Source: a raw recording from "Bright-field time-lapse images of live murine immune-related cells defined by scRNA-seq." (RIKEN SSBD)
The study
Single live mouse cells were filmed without labels, then isolated by an automated cell picker and profiled by single-cell RNA sequencing, which assigned each cell's type. One set covers three cell lines (T cell, leukemia, hematopoietic progenitor); another covers primary CD4+ T, CD8+ T and B cells.

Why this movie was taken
It is one of many single-cell recordings in a collection pairing live bright-field images with sequencing-defined cell types. This cell was assigned to the T cell line; the three lines were probably imaged as a mixture (inferred from the file name). No treatment, stimulus or control is recorded; medium, temperature and substrate are unknown. Nikon Ti2-E, 20x objective, one focal plane, greyscale; brightness is optical contrast and depends on focus, not a reporter. 30 frames, 1 min apart, 0 to 29 min. The field is a 32 x 32 µm crop, enlarged 4x from 100 x 100 pixels (0.08 µm per pixel as shown), so fine detail is limited. The crop appears re-centred on the cell in each frame, so travel cannot be read, and neighbours or debris may shift because the crop moves. Any other cell in view is of unknown type.

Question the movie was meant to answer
What do the outline, size and internal bright-field texture of this cell look like over 29 min, and do they change?

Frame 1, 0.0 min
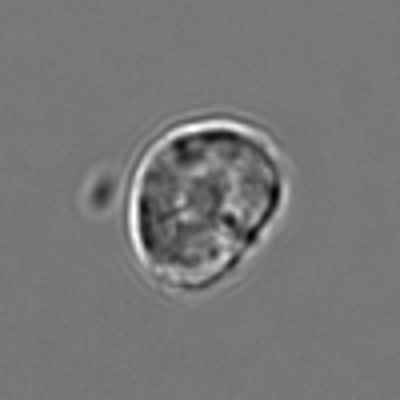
This is a single living mouse cell, later assigned by its RNA to a T cell line. Such cells typically have a large nucleus with prominent nucleoli inside a thin shell of cytoplasm that holds mitochondria, vesicles and lipid droplets. Beneath the membrane, an actomyosin cortex sets the shape: even tension keeps an unattached cell round, while local actin growth or cortical weakening produces protrusions, blebs or a polarised, crawling form. With no recorded stimulus, the movie probes how much the outline, size and contents of this cell vary on their own over half an hour.

The cell now looks intact and probably viable, with a continuous, sharply refracting edge and a textured interior. It spans roughly 12 to 14 µm, larger than a typical resting primary T cell and consistent with a growing line. It is rounded but not symmetric: one flank is flattened and slightly indented, suggesting uneven cortical tension or weak polarity, though no clear lamellipodium, uropod or bleb is visible. The rounded grey central area may be a nucleolus or part of the nucleus, and the compact dark spots near the flattened flank may be vesicles or droplets; without labels, neither is certain. The small body beside the cell could be debris or a shed vesicle.

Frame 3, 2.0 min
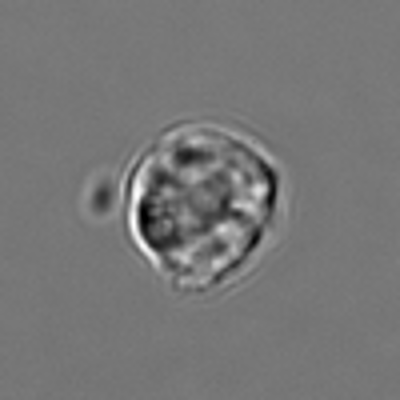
The cell is reshaping its edge within a minute or two while keeping its overall size, so its cortex is active and not at rest. The shoulder next to the flattened flank became more angular by 1 min, and the cell end below that flank pushed out as a shallow bulge. By 2 min that end has narrowed to a blunt tip, and the indentation is less obvious. A pale, weakly refracting margin now replaces much of the sharp rim at the opposite end. It could be a low bleb or thin cytoplasmic protrusion, though a tilt or focus change could also weaken the rim.

Such shifts would fit local actin growth and myosin tension redistributing cytoplasm, but the movie does not show the molecules. The contents shift too: the dark spot near the flank was sharply ringed at 1 min and is now a less distinct streak, suggesting organelle movement or a change in depth. The rounded grey central area persists, so it is probably a lasting structure, perhaps nuclear.

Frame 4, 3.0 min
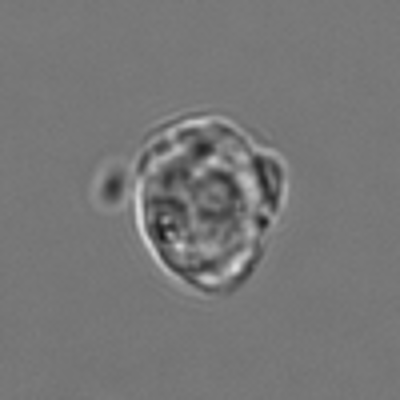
The cell has pushed out a distinct protrusion at the shoulder beside the flattened flank, its clearest shape change so far. Within one minute, a lobe about 2 µm deep and 5 µm wide at its base has appeared where the edge was only angular. A dark line separates it from the cell body. This could be a bleb, in which pressure drives membrane away from a weakened cortex and the old cortex remains at the base; one minute is ample, since in other cells blebs expand in about 10 to 30 s (PMC4632591). The lobe's angular outline and internal stripe also fit an actin-driven ruffle or fold; one frame cannot decide.

The main body has meanwhile become narrower and more egg-shaped, so cytoplasm is probably being redistributed, though projected area cannot give volume. The blunt tip below the flank has smoothed into a rounded end. The pale opposite margin has regained an outer rim, but toward the small body it is double, with dark grains between two bright lines, so a second sector is also lifting or folding. The central structure now shows a dark surround, consistent with a nucleolus or nuclear region, but focus also changed.

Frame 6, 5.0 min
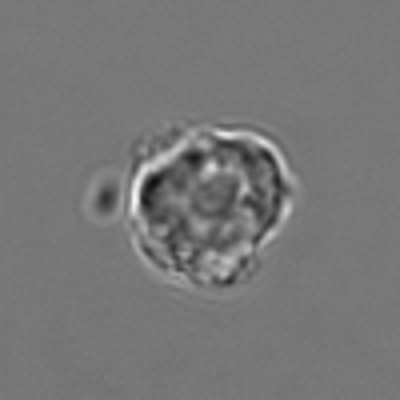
The cell is filling and widening its shoulder protrusion while new edge activity grows elsewhere, so the remodelling involves several sectors of cortex at once. By 4 min the lobe had broadened and its internal dark line was gone, with textured cytoplasm in its place. By 5 min it forms a wide flank, still notched at its lower end and with a small nub on its rim. This favours a bleb into which cytoplasm has flowed, either because its old cortex broke down or through gaps in it, as seen for the endoplasmic reticulum in blebbing carcinoma cells (PMC7817837); a ruffle folding back is still possible.

On the opposite side, the margin that was double at 3 min was layered over a wider arc at 4 min, and is now a grainy, weakly refracting fringe outside a bright, indented rim. That fringe may be a thin ruffle or the crumpled membrane of a retracting bleb. Below the small neighbouring body, a shallow crescent now lies outside a dark line, much as the first lobe did, so it may be a second bleb. The end below the flank has turned granular and lost its crisp rim.

The cell is rounder, about 13 µm across, and its central structure persists, so these changes are mainly peripheral and show no clear sign of lysis.

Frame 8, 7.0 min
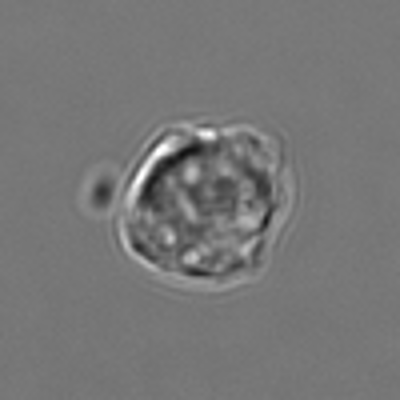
The cell keeps cycling its edge between smooth bulges and crumpled margins, with different sectors out of step. The filled shoulder flank had become a broad, crisp-edged dome ending at the notch by 6 min, and by 7 min that sector is irregular and granular, with a faint fringe outside a broken dark line. Smooth swelling followed by wrinkling fits a bleb that fills, rebuilds its cortex and is pulled in by myosin, though ruffling and focus changes could contribute. In other cells one bleb retracts in about 1 to 2 min (PMC4632591), so this sector, active since 3 min, may have produced several blebs in succession; frames a minute apart cannot tell.

The grainy fringe opposite gave way to a smooth bulge with a strong rim, while the crescent below the small body flattened at 6 min and rounded out again by 7 min. Pressure relieved in one sector probably shifts cytoplasm to another, since the cell stays about 13 µm across.

Two ringed bodies just over 1 µm wide appear near that edge at 6 min and remain as bright spots, perhaps vesicles or droplets. The central structure is now poorly defined, so nuclear rotation or a depth change is possible.

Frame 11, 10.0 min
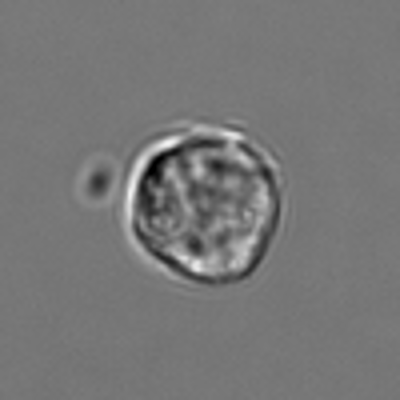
The cell has passed from its most crumpled state to its roundest outline so far within two minutes, suggesting that its cortex has re-formed and is pulling more evenly. At 8 min the shoulder and the flank facing away from the small body were a band of granular folds with no continuous rim. By 9 min a crisp edge enclosed that sector, leaving a small notch at the shoulder, and by 10 min the notch has almost gone, so the edge is about as smooth as at the start but without the flattened flank. Crumpling followed by rapid smoothing fits myosin-driven retraction of a bleb, though ruffles folding back, or a focal plane now nearer the cell's equator, could look similar.

A broad rounded bulge remains at the end below the flank, so tension is probably still slightly uneven. At about 12 µm across, the cell appears slightly more compact, consistent with its folds being drawn in.

The rounded central area was visible again at 8 min but is indistinct now, so its fading at 7 min was not a lasting loss. The bright spots are no longer traceable, probably from movement or depth change.

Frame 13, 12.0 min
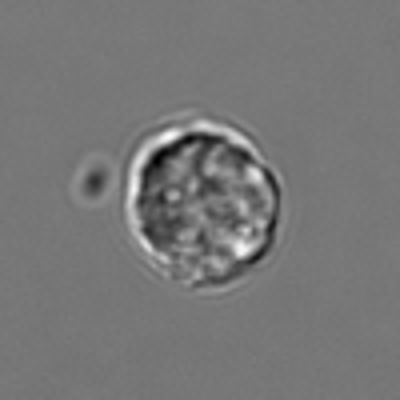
The smooth state was brief: within a minute the cortex buckled again, so the even tension I inferred at 10 min was at most a momentary balance. By 11 min the cell had become polygonal, with straight facets and shallow corners on the side facing the small body, a granular patch at the shoulder and a tapered end below the flank. Such faceting would fit patches of cortex contracting unequally, though low folds could look similar.

By 12 min the cell has rounded up, and activity has moved: the shoulder patch is smoothed over, while the tapered end is blunt, granular and without a sharp rim, probably ruffling or wrinkled membrane. The flank facing away from the small body carries a shallow, notched bulge, possibly a new bleb. The cell still spans about 12 to 13 µm, so cytoplasm is probably shifting within it.

A concentric central structure, perhaps a nucleolus, was clear at 11 min but is vague now. Bright ringed bodies, perhaps vesicles or droplets, are visible in both frames, but I cannot match them individually.

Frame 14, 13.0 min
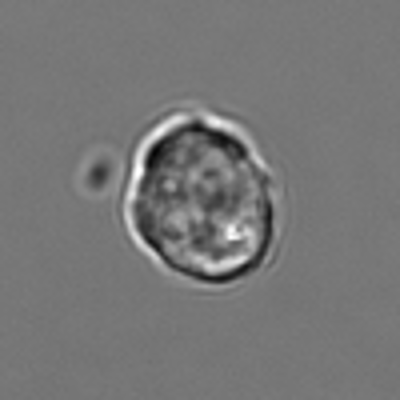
The cell has pulled its wrinkled end smooth within a minute, again showing how quickly its edge switches between crumpled and taut. The end below the flank, granular and without a sharp rim at 12 min, is now a rounded cap with a continuous dark border. Fresh cortex contracting under refilled membrane would do this, and so would a ruffle folding back; a change in the height of this end may have helped, since its border is dark where the opposite rim stays bright.

The possible bleb on the flank facing away from the small body has also flattened, leaving only a slight corner, so it was short-lived. The cell is now egg-shaped, roughly 11.5 by 13.5 µm, with a shallow dip on each side setting off a narrower far end. Uneven cortical tension could produce this mild waist, but it is too weak to call polarity.

A rounded pale area with a dark spot, perhaps nucleus with nucleolus, is discernible again near the centre. Bright bodies cluster near the smoothed cap, possibly vesicles or droplets carried by the shifting cytoplasm.

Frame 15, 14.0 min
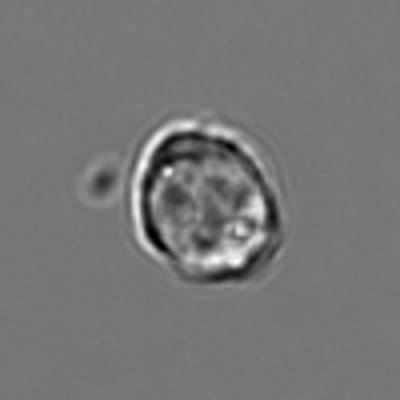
The cell has evened out its waist and drawn in slightly while its cortex buckles at the end below the flank, so the taut cap I described at 13 min lasted about a minute. The dips on both sides and the corner facing away from the small body are gone, leaving a smooth contour. The lower end is now angular, with a pale, low margin on one side and a faint doubled border on the other. Local contraction wrinkling the cortex or low ruffles could produce this.

At the narrower far end, a dark arc now separates a cap roughly 1.5 to 2 µm deep from the granular interior, resembling the line beneath the first lobe. It may be old cortex under a shallow bleb, but the cell has shortened a little, not lengthened, so a membrane fold, the nuclear edge or a focus shift fits as well.

A ringed body persists among the bright material near the lower end, probably a vesicle or droplet, and a small bright spot has appeared beside the small-body flank, just below the arc. The central nucleolus-like structure is indistinct again. The cell now spans about 11 by 13 µm.

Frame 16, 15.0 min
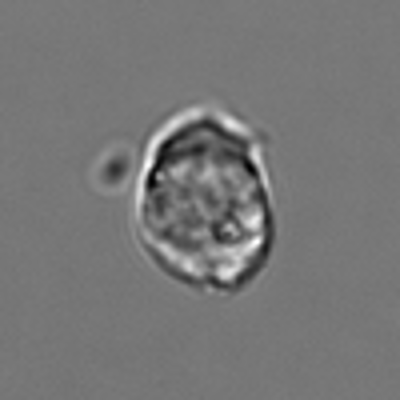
The cell has stretched along its long axis and narrowed slightly, going in one minute from about 11 by 13 µm to roughly 10.5 by 14 µm, its most elongated outline so far. Both ends extend. The cap at the far end has risen from a smooth dome to a blunt peak, still underlain by the dark arc, with a corner where it meets the flank facing away from the small body. Since the cell has now lengthened, a protrusion there is more likely than at 14 min. A bleb over old cortex would explain the arc, but its angular outline fits an actin-supported protrusion or fold equally well.

The opposite end has lost its angular, doubled border and tapers to a small cleft. Contraction around the middle probably squeezes cytoplasm toward both ends, although tilting could also change the projected shape.

The ringed body persists beside the bright material near that end, now more sharply bordered, so it is probably a lasting vesicle or droplet. The elongation is not yet evidence of stable polarity.

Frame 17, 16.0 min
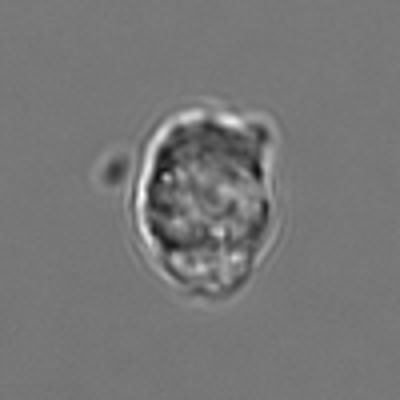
The cell goes on lengthening, from about 14 to 15 µm at a width near 11 µm, while its two ends become more different. At the far end the blunt peak has rounded off, and the dark arc has given way to mottled texture. As with the first lobe, this fits a bleb into which cytoplasm has entered as its old cortex breaks down or opens, though a fold relaxing or a focus change could also remove the line. A knob about 2 µm wide now projects from the corner on the flank facing away from the small body, where only a faint dark mark was visible at 15 min. It may be a small bleb or an actin-supported protrusion.

The opposite end has narrowed into a granular pocket, set off by shallow shoulders and a dark boundary, perhaps the nuclear edge. Contraction there could gather vesicles behind the nucleus, as in a uropod, but one minute of this shape does not establish polarity. The ringed body is no longer distinct; a bright spot lies nearby. Another, beside the small-body flank, persists.

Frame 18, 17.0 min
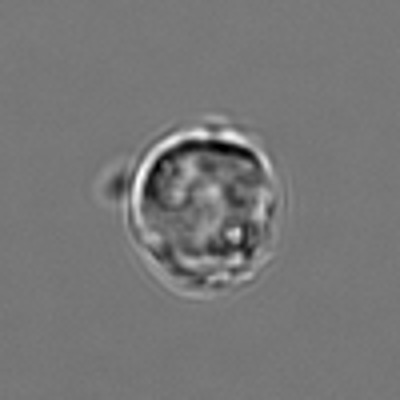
The cell has abandoned its elongated form within a minute, shortening from about 11 by 15 µm to roughly 11.5 by 13 µm, so the uropod-like arrangement did not become stable polarity. The knob has gone and the far end is now a smooth dome with a nearly continuous rim, apart from a tiny nub at its crest. Renewed cortical contraction probably pulled the knob in and evened out tension there; the thick dark band beneath the rim could reflect a steeper edge, but also a focus change.

The opposite end has not smoothed. Its granular pocket has flattened into a thin, layered margin, as expected if cytoplasm returned to the body and left excess membrane folded, though ruffles could look similar.

A bright, dark-bordered body now lies just inside this margin, perhaps one of the pocket's vesicles or droplets carried inward. A rounded structure nearer the small body is newly distinct, but whether it is a nucleolus or a vacuole is unclear.

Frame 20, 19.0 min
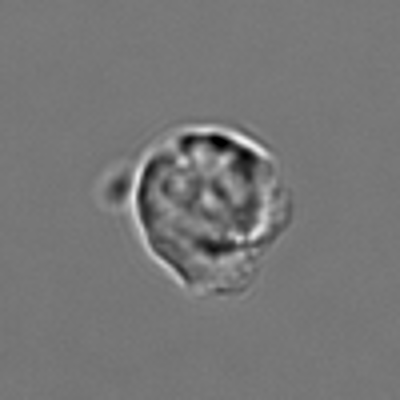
The cell is concentrating its edge activity in one broad sector, while the rest of its cortex stays taut. At 18 min the folds at the end below the flank became a blotchy, tapering pocket, and a similar patch formed on the flank facing away from the small body. By 19 min both are shallow, granular lobes, about 2 µm deep on the flank and 3 to 4 µm at the end. A sharp cleft separates them, and a bright and dark boundary divides them from the body.

The low contrast suggests thin cytoplasm, with larger organelles probably held behind that boundary. Actin-driven ruffles fit the granular texture; blebs over old cortex fit the internal line. Elsewhere the rim is crisp and has straightened into facets, suggesting tension that pushes cytoplasm toward the weaker sector. This resembles polarity, but earlier asymmetries vanished within minutes.

The rounded structure near the small body persists, so it is probably a real organelle or nucleolus. The bright body has become small spots beside the boundary.

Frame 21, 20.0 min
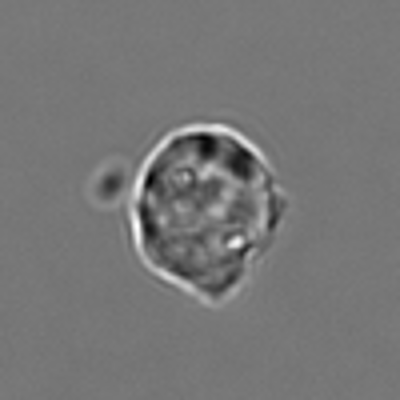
The cell has resolved its two lobes in opposite ways within a minute: cytoplasm has entered the end lobe while the flank lobe has shrunk. At the end, the bright and dark boundary has largely gone, textured cytoplasm continues toward a blunt point, and a crisp rim replaces the granular margin. This favours a bleb whose old cortex broke down or opened as new cortex formed under its membrane, although a ruffle filling in, or a focus change, could look similar. The flank lobe is now a thin triangular fringe outside a nearly continuous inner edge, as expected if contraction drew it back.

The cleft between them persists as a notch, perhaps where the cortex stayed anchored. A bright body about 1 µm wide sits just inside it, probably a vesicle or droplet. The rounded structure near the small body now looks like a compact ring, which makes a vesicle or vacuole somewhat more likely than a nucleolus. The cell has lengthened by about 1 µm, to about 12 by 13.5 µm, but its tapered end is not yet evidence of stable polarity.

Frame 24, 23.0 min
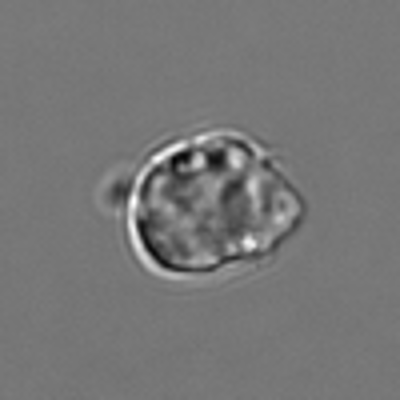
The cell has shifted its long axis by about a quarter turn, pulling in the end below the flank while extending the flank that faces away from the small body. The flank lobe, only a thin fringe at 20 min, refilled: by 21 min it was a smooth, textured dome, and the cleft beside the rounded end lobe had deepened. By 22 min the cleft had opened out and the flank was a low, granular fringe. By 23 min the flank forms a blunt, textured cone, the end is flattened, and the cell spans about 14 by 11.5 µm.

Contraction at the end probably drove cytoplasm into a weaker flank cortex, although actin-driven protrusion could also contribute. A bright body stays near the former cleft throughout, which argues against simple in-plane rotation and suggests a vesicle or droplet held near the cortex. Two bright bodies with dark partners stand out at the far end, while the ringed structure near the small body is no longer distinct. One minute of this tapered shape does not show stable polarity.

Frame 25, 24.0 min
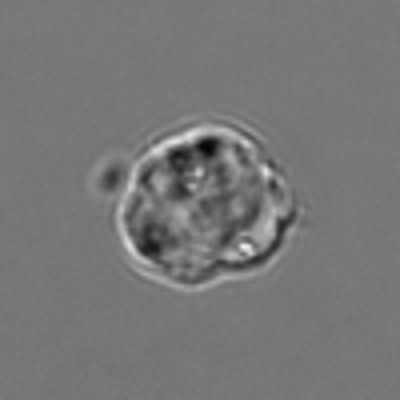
The cell has drawn back the tip of its flank cone and broadened, so the quarter-turn in its long axis did not lead to stable polarity. It now spans about 14 by 12.5 µm, and the cone is reduced to a wrinkled corner with dark spots, as contraction of its cortex would leave it. Cytoplasm has probably moved into the sectors beside it: the end below the flank, flattened a minute ago, bulges again as a shallow granular lobe, and the edge between cone and notch has swelled into a smooth dome. Its projected area is 11 to 16% larger than at 23 min, which fits lobes spreading outward while the body flattens, and need not mean that volume has grown.

Beneath that dome lies a pale crescent, up to about 2 µm deep, bounded inside by a dark arc. It could be a bleb over old cortex or organelle-poor cytoplasm beside the nucleus. The bright body, now clearly ringed, sits within it, again suggesting a vesicle or droplet held near the notch, which also persists. The paired bodies at the far end have given way to dark patches and smaller bright spots deeper inside, though the weaker rim there suggests focus also changed.

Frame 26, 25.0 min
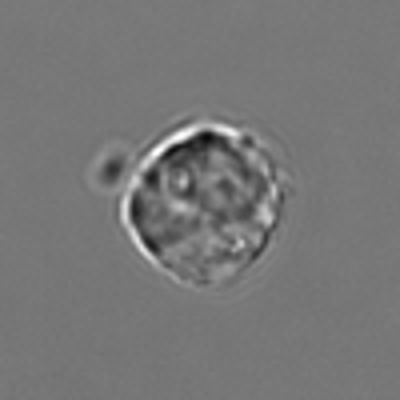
The cell has drawn its lobes back into one compact outline, going from about 14 by 12.5 µm to roughly 12.5 µm in both directions within a minute and losing most of the projected area it had just gained. The dome and the end lobe now merge into a single curve, and the notch between them has gone, so any cortical anchoring there was temporary. Textured cytoplasm has replaced the pale crescent and its dark inner arc. This favours a bleb that filled as its old cortex broke down or opened and was then pulled in by new contraction, although a focus change could also hide the arc.

The wrinkled flank corner has spread into a thin, beaded margin reaching the shoulder, probably excess membrane folded by retraction. The side facing the small body has straight facets, suggesting taut cortex, while the end below the flank tapers behind a weak rim. The bright body is smaller and less distinct but stays near the former notch. A ringed structure with a bright centre is visible again near the small body, perhaps the earlier vesicle or vacuole.

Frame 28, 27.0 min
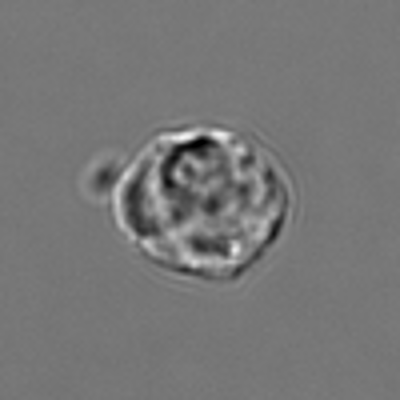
The cell is widening as its taut side gives way, going from about 12.5 µm in both directions to roughly 13.5 by 11.5 µm; it shortens as it widens and its projected area does not rise, so cytoplasm is redistributed and the cell is not spreading. By 26 min the beaded margin had become a smooth rim and the cell was nearly round, which supports retracted membrane being taken up under fresh cortex. By 27 min the side facing the small body, straight and apparently taut at 25 min, bulges toward that body, while the far and lower ends have drawn closer together.

A dark arc that separated from the far-end rim at 26 min now curves deeper inside, leaving a paler zone beneath the bulge. This could be old cortex under a broad bleb, but its curve around a rounded, mottled region would also fit the nuclear edge. A focus change may add to the contrast.

The lower end has regained a firm border with a sharp corner, so its weak rim was temporary. A bright body with a dark partner lies near the former notch, possibly the earlier vesicle or droplet. The ringed structure cannot be confidently matched.

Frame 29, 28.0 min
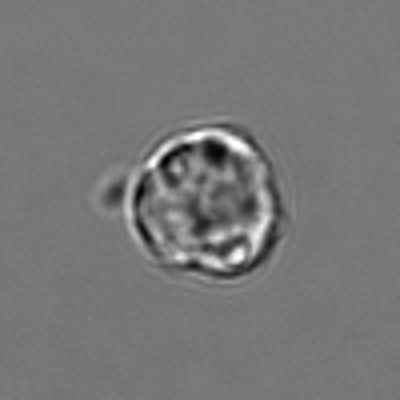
The cell has reversed its sideways widening within a minute, rounding up from about 13.5 by 11.5 µm to roughly 12 to 12.5 µm in both directions. Both flanks draw in, the bulge toward the small body becomes a smooth curve and the sharp lower corner is now rounded. Renewed cortical contraction would do this. The thicker, more continuous bright rim fits a steeper edge, though focus may also have shifted.

The pale zone under the bulge has closed, and short dark segments now lie just inside the rim. This fits a broad bleb pulled back, but a shifting nucleus would also remove the gap. Tension is still not quite even: a shallow notch marks the lower end, and a slight kink lies on the rim above the small body. That body stays beside the retreating edge, so it may be attached.

The bright body near the lower end persists, larger and closer to the rim, probably a vesicle or droplet. A small ringed body with a bright centre lies near the kink, but I cannot match it to earlier ones.

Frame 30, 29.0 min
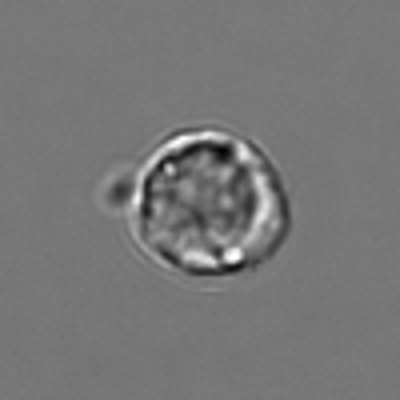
The cell ends the movie by evening out most of its cortex while one sector gives way. The notch at the lower end and the kink above the small body have smoothed into a firm, rounded edge, as renewed contraction would produce. On the flank facing away from the small body, a smooth crescent about 2 µm deep now lies outside a bright inner boundary and ends at a small corner near the lower end. Its pale, nearly featureless content suggests fluid cytoplasm pushed out ahead of organelles, so a broad bleb over old cortex is the likeliest reading; a membrane fold or tilt remains possible.

The bright body near the lower end stays at the base of the crescent, and a bright spot near the former kink probably matches the ringed body there.

Over 29 min, the outline and texture kept changing while the cell, now about 12.5 by 11.5 µm, stayed similar in size. The small body stayed within about 2.5 µm of the same flank throughout, so the cell either travelled little relative to it or carried it along. It showed no lasting polarity, division or lysis, consistent with repeated cycles of cortical failure and repair.

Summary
This T-line cell probably sets its shape through a contractile actomyosin cortex that confines pressurised cytoplasm. Where the cortex weakens, the edge bulges; where it re-forms and contracts, the edge wrinkles and is drawn in. The movie shows the edge cycling, not the molecules. A lobe appeared at the shoulder by 3 min, held textured cytoplasm by 4 min, formed a dome by 6 min and was crumpled by 7 to 8 min. In other cells blebs expand in about 10 to 30 s and retract in 1 to 2 min (PMC4632591), so with frames a minute apart one active sector may hide several blebs. The outline was nearly round at 10 min, then buckled into facets at 11 min. The cell stretched from 14 min to about 11 by 15 µm at 16 min, with a granular pocket at one end, and shortened again by 17 min. Two lobes stood out at 19 min, and by 23 min the long axis lay about a quarter turn away, ending in a flank cone that was largely withdrawn by 24 min as the cell broadened. The cell widened at 27 min, rounded at 28 min and carried a pale crescent at 29 min. No elongated form lasted more than a few minutes. A small body stayed beside the same flank throughout, so the cell travelled little relative to it or carried it.

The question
The outline changes continually, between nearly round (10, 28 min), elongated (15 to 16 min), conical (23 min) and lobed (3, 19 min). Size changes little: the cell is usually about 12 to 14 µm across, with no steady growth or shrinkage. Its projected area scatters by about 6%, with a brief rise of 11 to 16% at 24 min, but projected area cannot establish constant volume. The interior stays granular, but its pattern rearranges: bright bodies move or fade, and a nucleolus-like centre comes and goes. The movie answers the question clearly for outline, reasonably for projected size and only partly for texture, because a single focal plane cannot separate organelle movement from tilt or defocus. In three other cells of this line the outline also lobed or notched, moving on average about 0.2 to 0.4 µm per minute, against 0.4 here; one leukemia-line cell stayed nearly round at about 0.1. The remodelling is thus unlikely to come from the imaging, and its strength varies between cells, but so few cells cannot define the line.

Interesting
1. Several lobes had an inner line that vanished as texture entered (3 to 4, 19 to 20, 24 to 25 min). This suggests blebs whose old cortex breaks down, as in *Dictyostelium* (PMC12699424), or lets cytoplasm through gaps, as in carcinoma cells (PMC7817837); moderate confidence, since ruffles or focus could mimic it. Test: image F-actin, myosin and membrane reporters every few seconds, with and without myosin or Arp2/3 inhibition. Partial Arp2/3 loss makes primary T cells bleb (PMC7028084), so true blebs should persist or increase without it and ruffles should be lost.

2. Elongated forms collapsed within minutes and one re-formed along another axis (15 to 17, 23 to 24 min). The cell may be failing to stabilise polarity, perhaps for lack of adhesion or a chemokine cue; human T-line cells on ICAM-1 with CXCL12 quickly form a front and uropod, and lose them when microtubules are removed (PMC2808253). The collapse is clear; the cause is a guess. Test: compare inert, ICAM-1-coated and chemokine-treated surfaces, tracking uropod markers in uncropped movies.

3. A bright body lay in one edge sector, within a window of about 2 µm, in most frames from 13 to 29 min while the lobes around it changed. It may be a lipid droplet or vesicle held near the cortex, or merely kept out of thin protrusions. Confidence is low to moderate, as it is indistinct in some frames (16 and 26 min) and may not be the same body throughout. Test: lipid-droplet and lysosome dyes with fast three-dimensional tracking.

